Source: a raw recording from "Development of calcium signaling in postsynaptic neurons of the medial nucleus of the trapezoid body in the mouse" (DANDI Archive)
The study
The authors image calcium in neurons of the medial nucleus of the trapezoid body (MNTB), an auditory brainstem relay in which each neuron is driven by a giant glutamatergic synapse, the calyx of Held. Slices come from mice aged one day to three weeks, spanning hearing onset at about day 12, and receive transmitter receptor agonists or trains of electrical stimuli.

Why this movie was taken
It is one recording of many, collected to compare calcium signalling across ages and stimuli; it was not chosen for what it shows and may be uneventful. It is a brainstem slice from a female mouse at postnatal day 14, with electrical stimulation at 100 Hz; stimulation times are not stored. Left: widefield GCaMP fluorescence (brighter when calcium rises), fixed contrast, not bleach-corrected. Right: dF/F against each pixel's running 40 s median after linear detrending; dark grey is no change, black -4.2%, white +12.6%. Slow or lasting changes are therefore reduced there. Paired light and dark edges suggest tissue movement; horizontal bands or uniform shifts may be optical. Motion is uncorrected. The clip has 97 frames over 0-192 s, about 2 s apart, every second raw frame from 31-223 of 240, binned 4x4. Spatial scale is not recorded; orientation may be rotated or mirrored.

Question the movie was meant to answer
Does calcium-dependent fluorescence change in the slice during this recording with 100 Hz stimulation and, if so, when and where?

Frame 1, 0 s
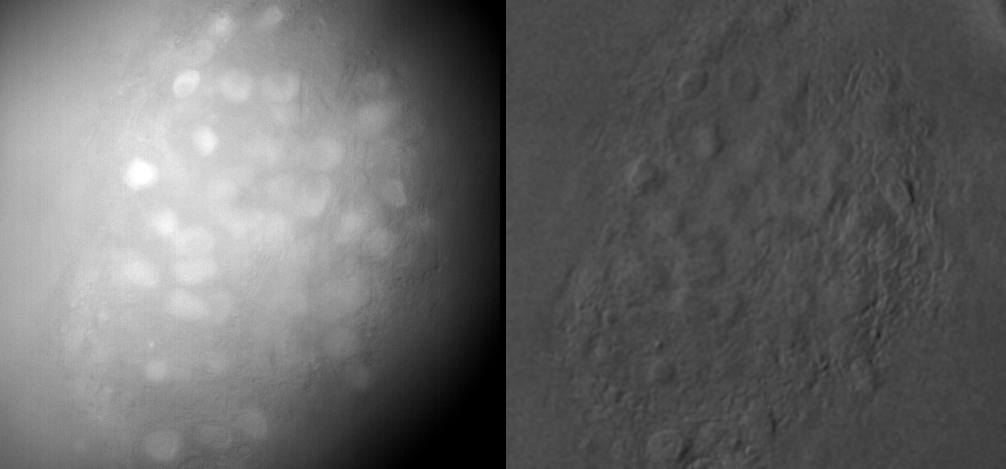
The MNTB neurons are near their calcium baseline at this moment, with no soma showing a uniform dF/F rise. The faint paired light and dark rims around cells and fibres fit slight tissue movement rather than calcium entry.

The rounded, closely spaced GCaMP-filled bodies are probably principal neurons. In the intact brainstem, each is driven by a globular bushy cell axon from the opposite cochlear nucleus, which ends as a calyx of Held around the soma. Glutamate from the calyx opens AMPA and NMDA receptors, and the neuron fires almost one-for-one, sending glycinergic inhibition to the superior olive. Calcium can enter through NMDA receptors, calcium-permeable AMPA receptors and voltage-gated channels, then is buffered, pumped out or stored.

At P14, about two days after hearing onset, this synapse is known to be getting faster, with NMDA currents shrinking. The 100 Hz train asks whether closely spaced inputs still make postsynaptic calcium accumulate faster than it is cleared, and in which cells. A few somata are much brighter than their neighbours in raw fluorescence, but differences in GCaMP expression, depth or resting calcium could each explain that; brightness alone does not show they are active.

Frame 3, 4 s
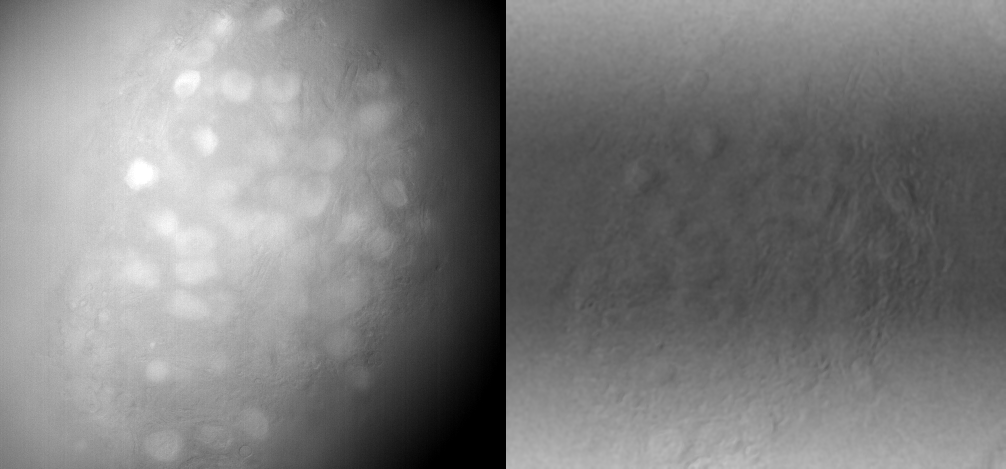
The MNTB neurons show no distinguishable calcium response over these 4 s. The dF/F rise at 4 s runs straight across the field in two broad bands, covering somata, the fibres between them and the dim margin alike, while cells between the bands stay near zero. Calcium entering through synaptic receptors or voltage-gated channels should instead follow cell outlines, so this is most likely uneven illumination or camera exposure. It could still hide a small response in neurons lying beneath the bands.

In neurons generally, a train that drives repeated spiking makes GCaMP brighten throughout the soma and then fade over roughly a second or more, as buffers, pumps and exchangers clear calcium and the indicator releases it. No soma does that here. Either the train has not arrived, or the neurons' calcium load is too small or brief to register at this sampling.

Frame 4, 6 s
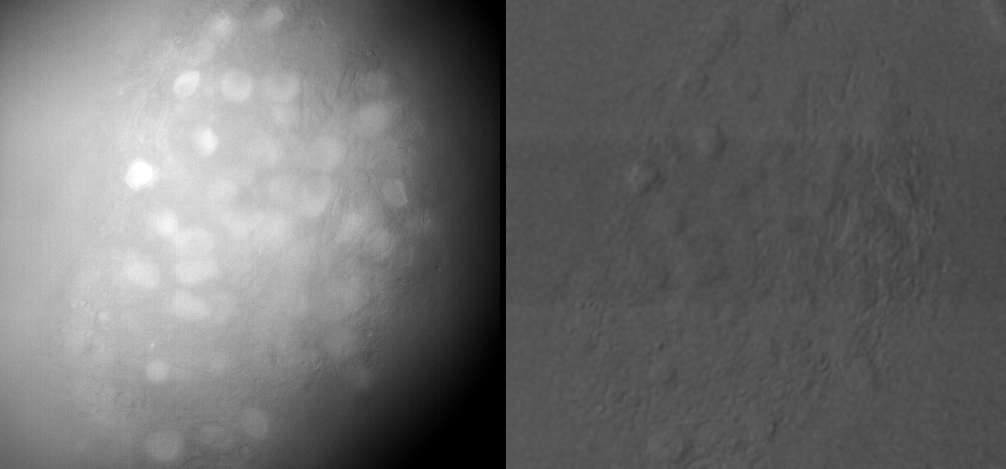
The MNTB neurons remain near their calcium baseline. The broad rise is gone by 6 s, and it has left no glowing somata behind in the regions it covered. That strengthens the optical reading, because a strong calcium load shared by many neurons would probably fade unevenly, with each cell's rate set by its own buffering, extrusion and calcium entry, instead of vanishing together from cells, fibres and dim margin.

A small, brief response under the bands still cannot be excluded: with about 2 s between frames, a neuron that cleared its calcium quickly could have returned to rest unseen. A large, lasting accumulation in those cells is unlikely. The brightest somata in raw fluorescence keep their brightness and show only shaded rims in dF/F, consistent with slight tissue shift. So far, nothing here shows that the 100 Hz train has reached these cells.

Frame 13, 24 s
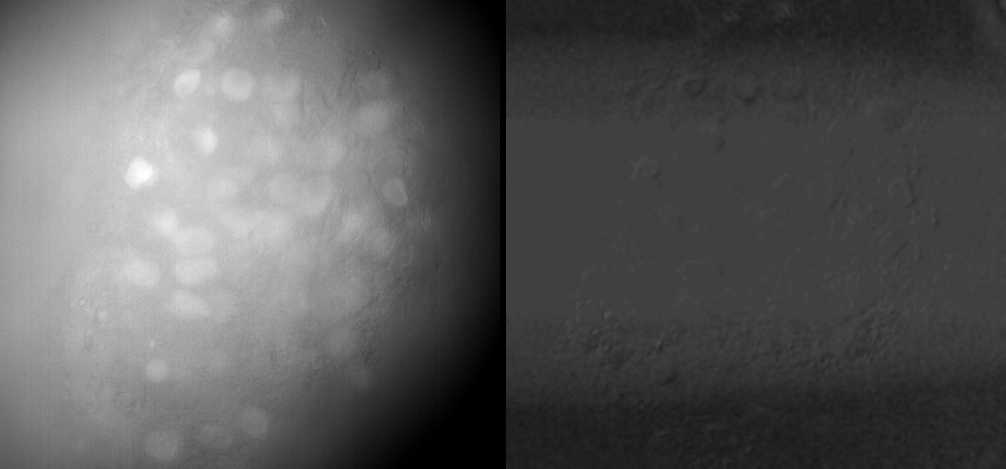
The MNTB neurons stay near baseline from 6 to 24 s, with no soma filling with a calcium signal and then decaying. That quiet is plausible for a slice. The cochlea that drives bushy cells in the animal is gone, so calyces probably release only occasional vesicles unless their axons are stimulated. Low-threshold Kv1 channels in MNTB neurons are also known to hold back extra spikes, while Kv3 channels shorten each one, limiting calcium entry.

Near two opposite edges of the field, dF/F jumps up by about 2% at 14 s, falls from 16 to 20 s, rises briefly again at 22 s and falls by nearly 2% at 24 s, crossing somata and the areas between them alike. Such reversals within 2 s, shared by cells and neuropil, favour an optical cause over cellular calcium. Crescent-shaped rims strengthen on several somata around 16-20 s, as expected if the slice shifts slightly. The flat middle at 24 s means those pixels lie at their running median, so it cannot by itself prove inactivity. The raw somata give no sign of a train response either.

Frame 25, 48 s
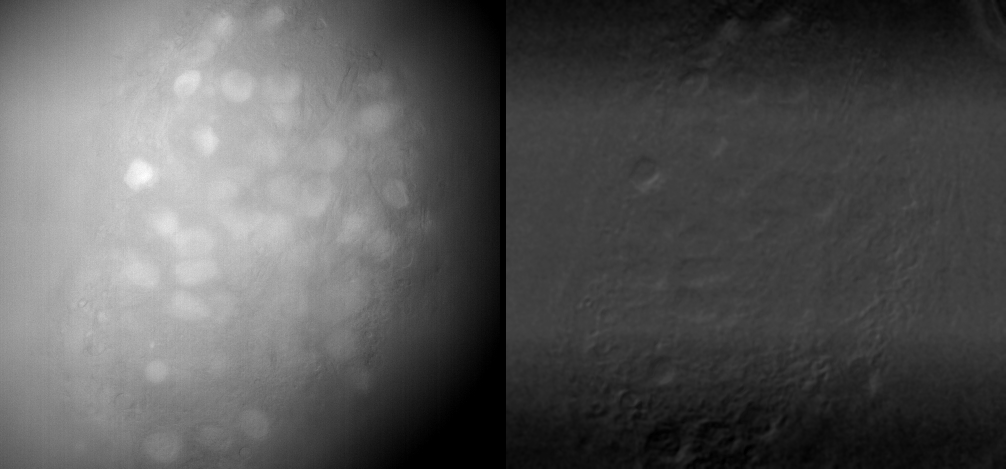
The MNTB neurons still show no calcium response to a train between 24 and 48 s. An evoked response should be patchy: in other work, most principal neurons receive a single calyx, so a cell should respond only if its own axon survived slicing and was recruited by the electrode. Here dF/F instead falls across nearly the whole field by 32 s, rises toward two opposite edges at 36-44 s, then falls there again at 48 s. Somata, fibres and margin change together, again pointing to an optical cause. One soma near an edge looks slightly lighter than its dimmed surroundings at 28 s, but this does not persist or build into a response.

The slice itself is moving. By 48 s the brightest soma has one dark and one light rim, and several raw somata sit slightly displaced in the same direction. Drift or relaxation of the tissue probably explains this better than calcium entering one side of each cell.

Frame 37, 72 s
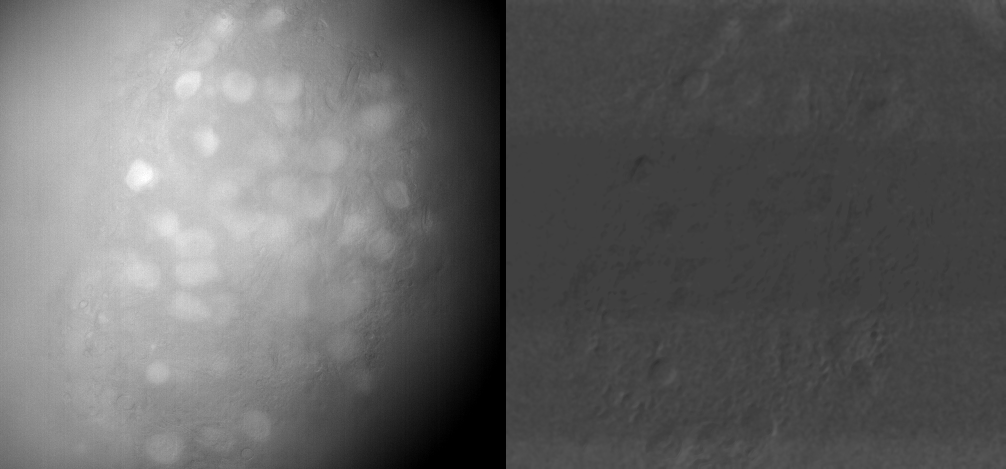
The MNTB neurons again pass 24 s without a recognisable calcium response. At 52 and 64 s dF/F is nearly flat across the field, and between those times it dips toward two opposite edges, through somata and cell-poor tissue alike. A train-driven load should instead rise in particular somata and outlast the stimulus. At 72 s a few central somata are faintly darker than their surroundings. That is the wrong sign for calcium entry and is small enough to come from a slight focus change.

The tissue moves back and forth: the brightest soma's light and dark rims have swapped sides by 56-60 s compared with 48 s, then weaken. This corrects my earlier suggestion of drift or relaxation; bath flow gently rocking the slice is a better guess. Because the edge darkening accompanies both displacements, movement in one direction does not explain it. Brief calcium transients between frames remain possible, but sustained accumulation is not evident.

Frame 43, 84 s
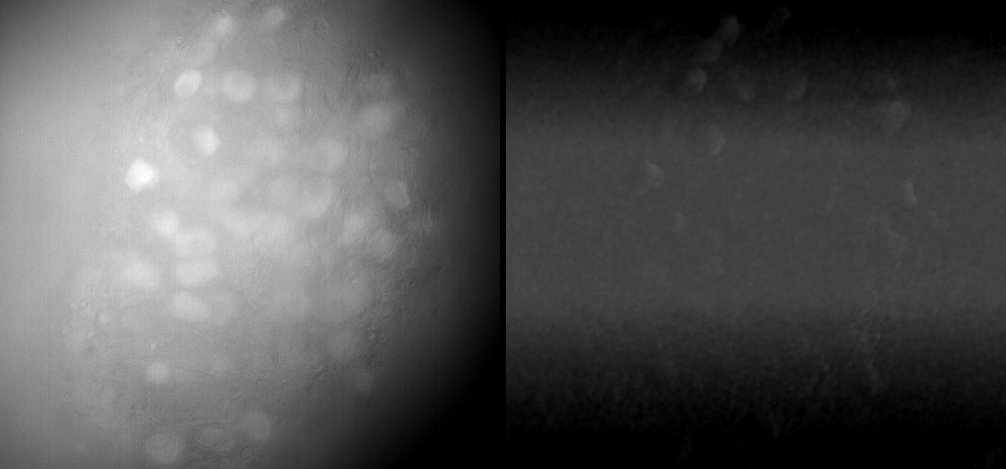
Several MNTB somata become faintly lighter than their surroundings by 84 s, the first change in this recording that partly follows cell outlines. It appears in a chain of somata near one edge of the field, starting faintly at about 70 s and reaching 1-1.6% by 82 s, and later in a few cells along the dim side of the nucleus, while many neighbours stay flat.

Calcium accumulation in a subset of neurons is possible, since only some would keep a working calyx. But a 100 Hz train should load a cell within a frame or two and then let it recover, whereas this builds over many frames. Several patches are crescents or slivers on the same side of their cells, and the brightest soma first shows a dark opposite rim. Slight displacement with refocusing is therefore the better guess, although the more filled patches remain ambiguous.

The abrupt fall at 84 s covers somata and intervening tissue in two broad bands, so it is probably optical. Whether the lightened cells fade independently would help distinguish these explanations.

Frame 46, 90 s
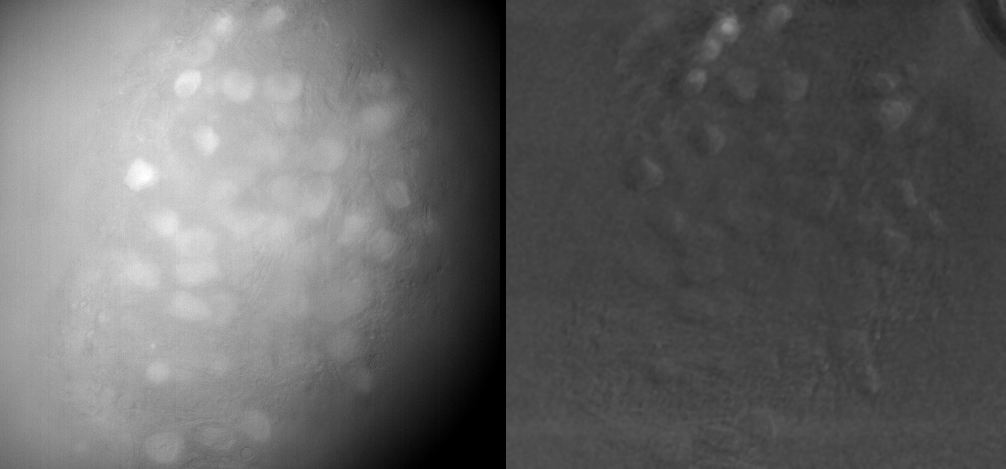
A small group of MNTB somata stays lighter than its surroundings through 90 s, so whatever began around 70 s has not faded. When the broad dark bands lift abruptly between 88 and 90 s, the chain near one edge stands out as three or four nearly filled bodies, with one cell on the dim side fainter. The cells' persistence while the bands vanish separates the two signals and supports an optical origin for the bands.

A slow calcium rise in these neurons is now harder to dismiss, for example from weakened extrusion or store release in stressed cells, but that is a guess. A brief 100 Hz train would more likely give a fast rise and decay. Movement also remains a strong alternative: the brightest soma has a dark rim opposite a light one, and fibres beside the chain show paired streaks. A tilt or focus shift could brighten some cells while leaving most central neurons flat. No synchronous train response is evident.

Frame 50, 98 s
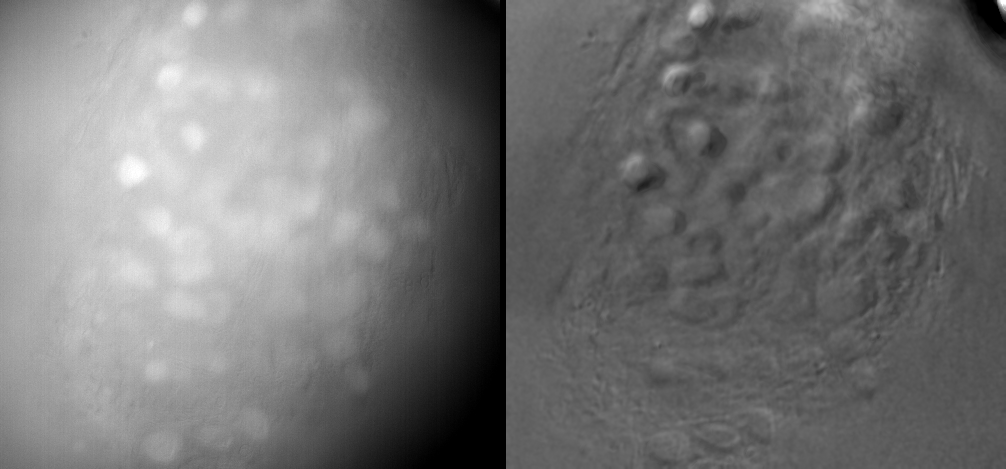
The MNTB tissue is strained between 92 and 98 s while its fluorescence rises diffusely, so this is the likeliest moment for the 100 Hz train. By 94 s dF/F is about 1% above its median in the central nucleus and above 3% toward the object at the field's corner; the centre reaches about 1.5% by 98 s. In the centre the rise shades off away from the object instead of ending in straight fronts. In four other recordings cut over the same raw frames, the middle of the field also peaks at 94 s, and in two of them a few somata clearly fill, so the train probably starts at about 92 s.

Calcium in many dendrites and somata at different depths, blurred by scattering, could give such a glow. But somata, neuropil and cell-poor tissue brighten together, and no soma followed through the shift gains more than about 1% over its surroundings, so a synaptic response is possible but not shown. Tissue crowding or refocusing could also brighten the field.

Somata nearest the object shift by about a cell width away from it, the brightest soma less, and cells at the opposite edge hardly at all, so the slice is strained rather than carried as a block. Nearby somata blur, probably leaving focus. The object may be a stimulating electrode that moves when current passes; in one of the other recordings an object also enters the edge then. The chain that lightened from about 70 s lies in the most displaced region, which weakens the idea of a slow calcium rise there.

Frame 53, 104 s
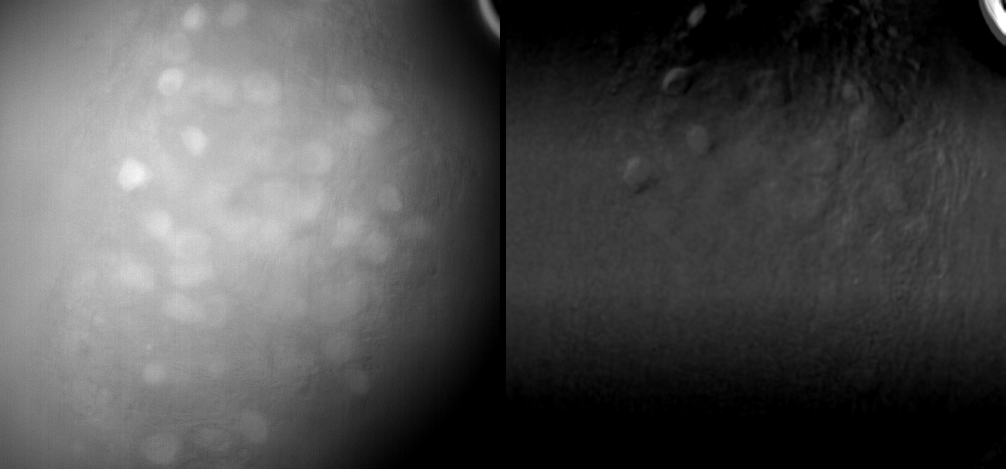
The MNTB tissue settles into a new, partly displaced position between 98 and 104 s, and the diffuse brightening that came with the strain is lost. The central nucleus stays about 1.3% above its median at 100 s, then falls to near zero by 102 s. A fall within a few seconds of a train would suit calcium clearance, but fluorescence drops in the same proportion in neuropil and cell-poor tissue, as in the field-wide optical shifts, while the extra brightness on the object's side remains with the displacement. A calcium response therefore cannot be separated here from illumination and strain, and no soma rises or decays on its own.

Most of the remaining shift occurs by 100 s, and somata then hold nearly still. Cells near the object regain crisp outlines, so the tissue is coming back into focus and their clearer appearance need not mean higher calcium. The dF/F rims fade across the central and far nucleus by 102 s but persist near the object, consistent with strain that is greatest there. The object's bright curved edge enters the corner at 100 s and stays, making a glass pipette or electrode plausible, though its identity is not shown.

At 104 s, dark bands abruptly cover cells and empty tissue alike, most likely optically, and could hide small responses. No soma shows a lasting rise after the deformation, which gives no support to pressure-triggered calcium entry.

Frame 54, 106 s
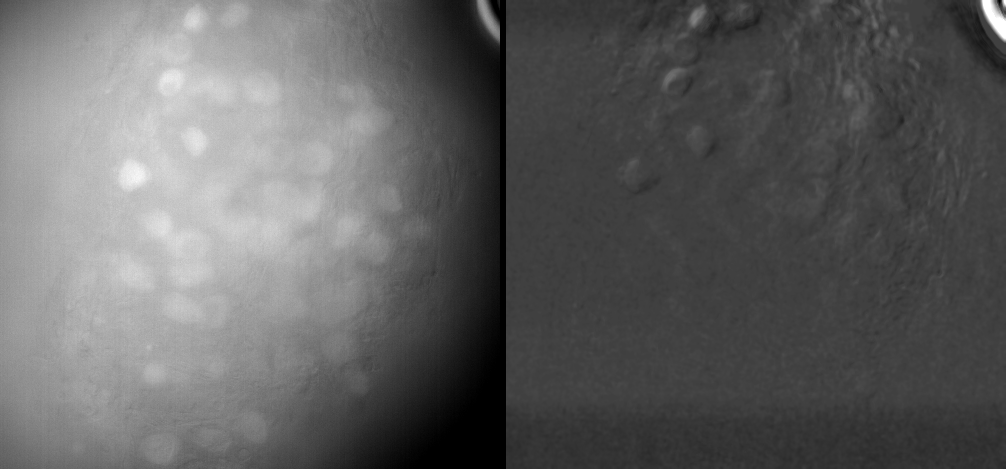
The MNTB neurons emerge from the dark bands with no sign of a calcium load. In 2 s, dF/F in the covered regions returns to near zero across somata, fibres and cell-poor margin together, leaving only a slightly darker strip along the edge farthest from the object. Cells clearing calcium would not recover in step with the empty tissue between them, so this again favours an optical cause. The previously hidden somata far from the object are flat, making a large, lasting response there unlikely, though a brief one could have been missed.

The strained tissue near the object is nearly still in raw fluorescence, yet its somata keep light and dark rims and its fibres remain streaked. One soma by that edge looks more filled, but its neighbour is mainly dark-rimmed, which fits displacement or refocusing better than shared synaptic drive. These rims compare cells with a 40 s median, so they can outlast the movement, and their fading elsewhere need not mean the tissue has sprung back.

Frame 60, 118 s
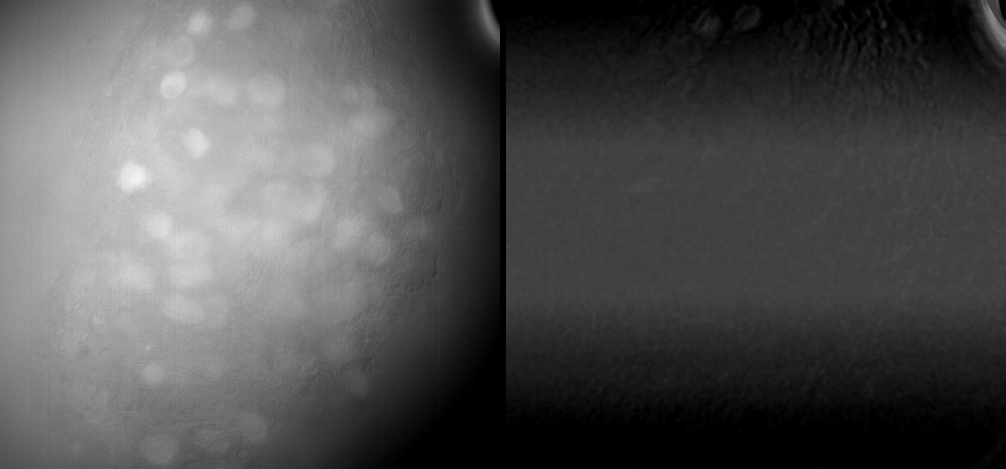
The MNTB neurons show no calcium response from 106 to 118 s, and the strained tissue stays mostly displaced. Near the object, somata creep slowly back toward where they started, recovering roughly a tenth to a seventh of their shift, while distant cells hardly move. The object's bright edge dims and blurs over the same seconds, so the load on the tissue may be easing as the object shifts or leaves focus. Slow viscoelastic recoil fits: live mouse brain slices are strongly viscoelastic under indentation [PMC6104037], though the force itself is not visible here.

Most soma rims and fibre streaks fade between about 110 and 114 s, far more completely than the cells return. Their loss is therefore probably the running median adopting the new position, rather than neurons clearing calcium. Two somata and the rippled fibres closest to the object keep their edges, as expected where movement continues. A faint streak on the brightest soma from 114 s covers only part of the cell and does not build into a whole-cell rise.

At 118 s, broad dark bands again cross cells and cell-poor tissue together, most likely optically. The clearer view just before them gives no sign of a sustained train-driven load.

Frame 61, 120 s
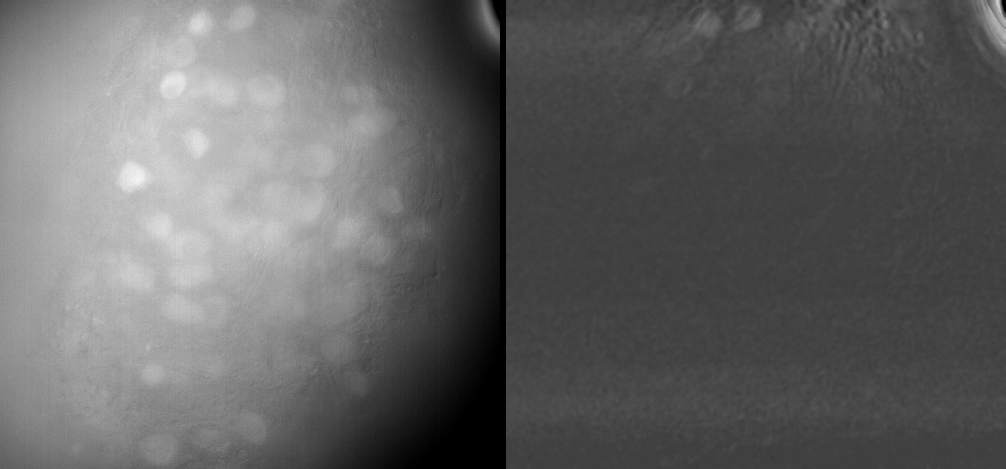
The MNTB neurons come out of the dark bands at 120 s without a train response across the nucleus. Over 2 s, dF/F returns to about zero or slightly above in somata, fibres and cell-poor margin together, and the uncovered cells far from the object are flat. As before, this shared recovery fits an optical cause, not many neurons clearing calcium in step.

The exception is the pair of somata at the edge nearest the object, which now look lighter across most of their bodies. A modest calcium rise in these two cells is possible, from surviving calyces or from mechanical stress. However, both already stood out faintly within the band at 118 s, so its lifting may simply have revealed them. They also lie beside fibres that remain rippled, where the tissue was still creeping, so slight refocusing is the better guess. A fade while the cells stay still and in focus would favour calcium.

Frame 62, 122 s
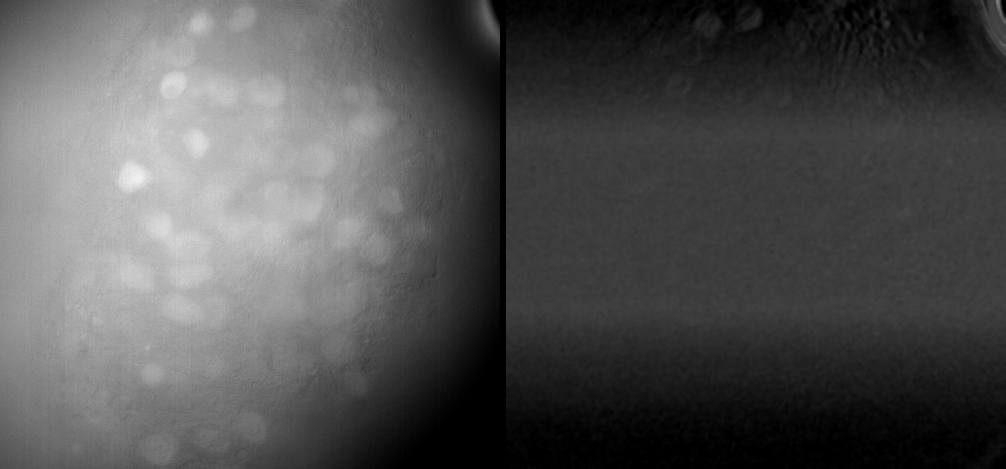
The MNTB neurons show no calcium response between 120 and 122 s. The dark bands return within 2 s along two opposite edges, lowering dF/F in somata, fibres and cell-poor margin alike, while central neurons between the bands stay flat. Resting neurons have little calcium to lose, and a fall shared with empty tissue does not fit clearance by pumps and exchangers, so this is again most likely optical.

The two lighter somata at the object's edge of the field darken with their surroundings but remain lighter than them, now partly as outlines. That is not the independent fade that would have favoured calcium clearance. Their contrast has survived the bands lifting and returning, as have the rippled fibres beside them, so a lasting offset from displacement or refocusing remains the better guess. A small, sustained calcium rise in these two cells cannot be excluded, and the bands could hide weak responses in other covered neurons.

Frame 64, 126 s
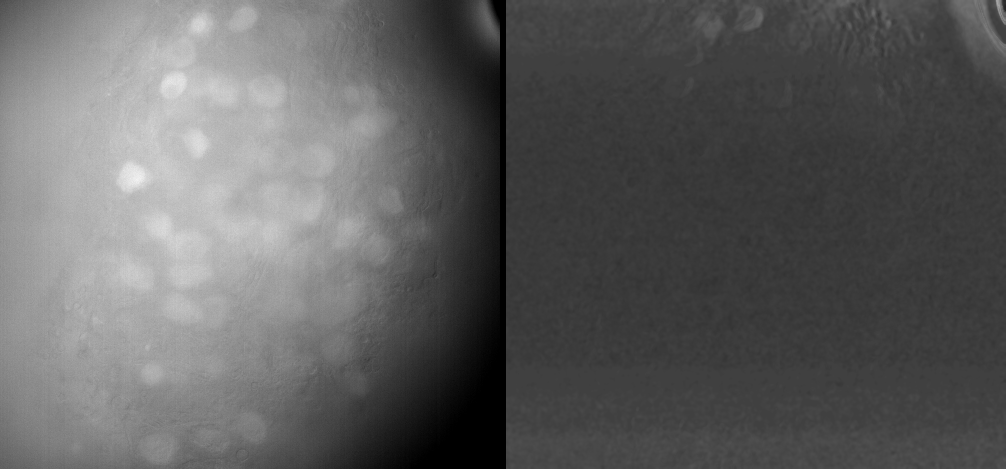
The MNTB neurons stay without a recognisable train response from 122 to 126 s. The dark bands shrink toward their two edges by 124 s and are gone by 126 s, leaving both margins slightly above zero. Somata, fibres and cell-poor tissue recover along the same straight fronts, which again fits an optical cause, and the uncovered cells far from the object are flat.

The two lighter somata on the object's edge keep their contrast through this change, one with a bright rim and the other patchy, while hardly moving. Several other somata lie closer to the object and show little or no rise, so distance from it does not explain the pair. Local tilt or refocusing is still the better guess, since the fibres beside them remain rippled. A small calcium elevation lasting several seconds is possible, but without a clear onset and decay it cannot be tied to the 100 Hz train.

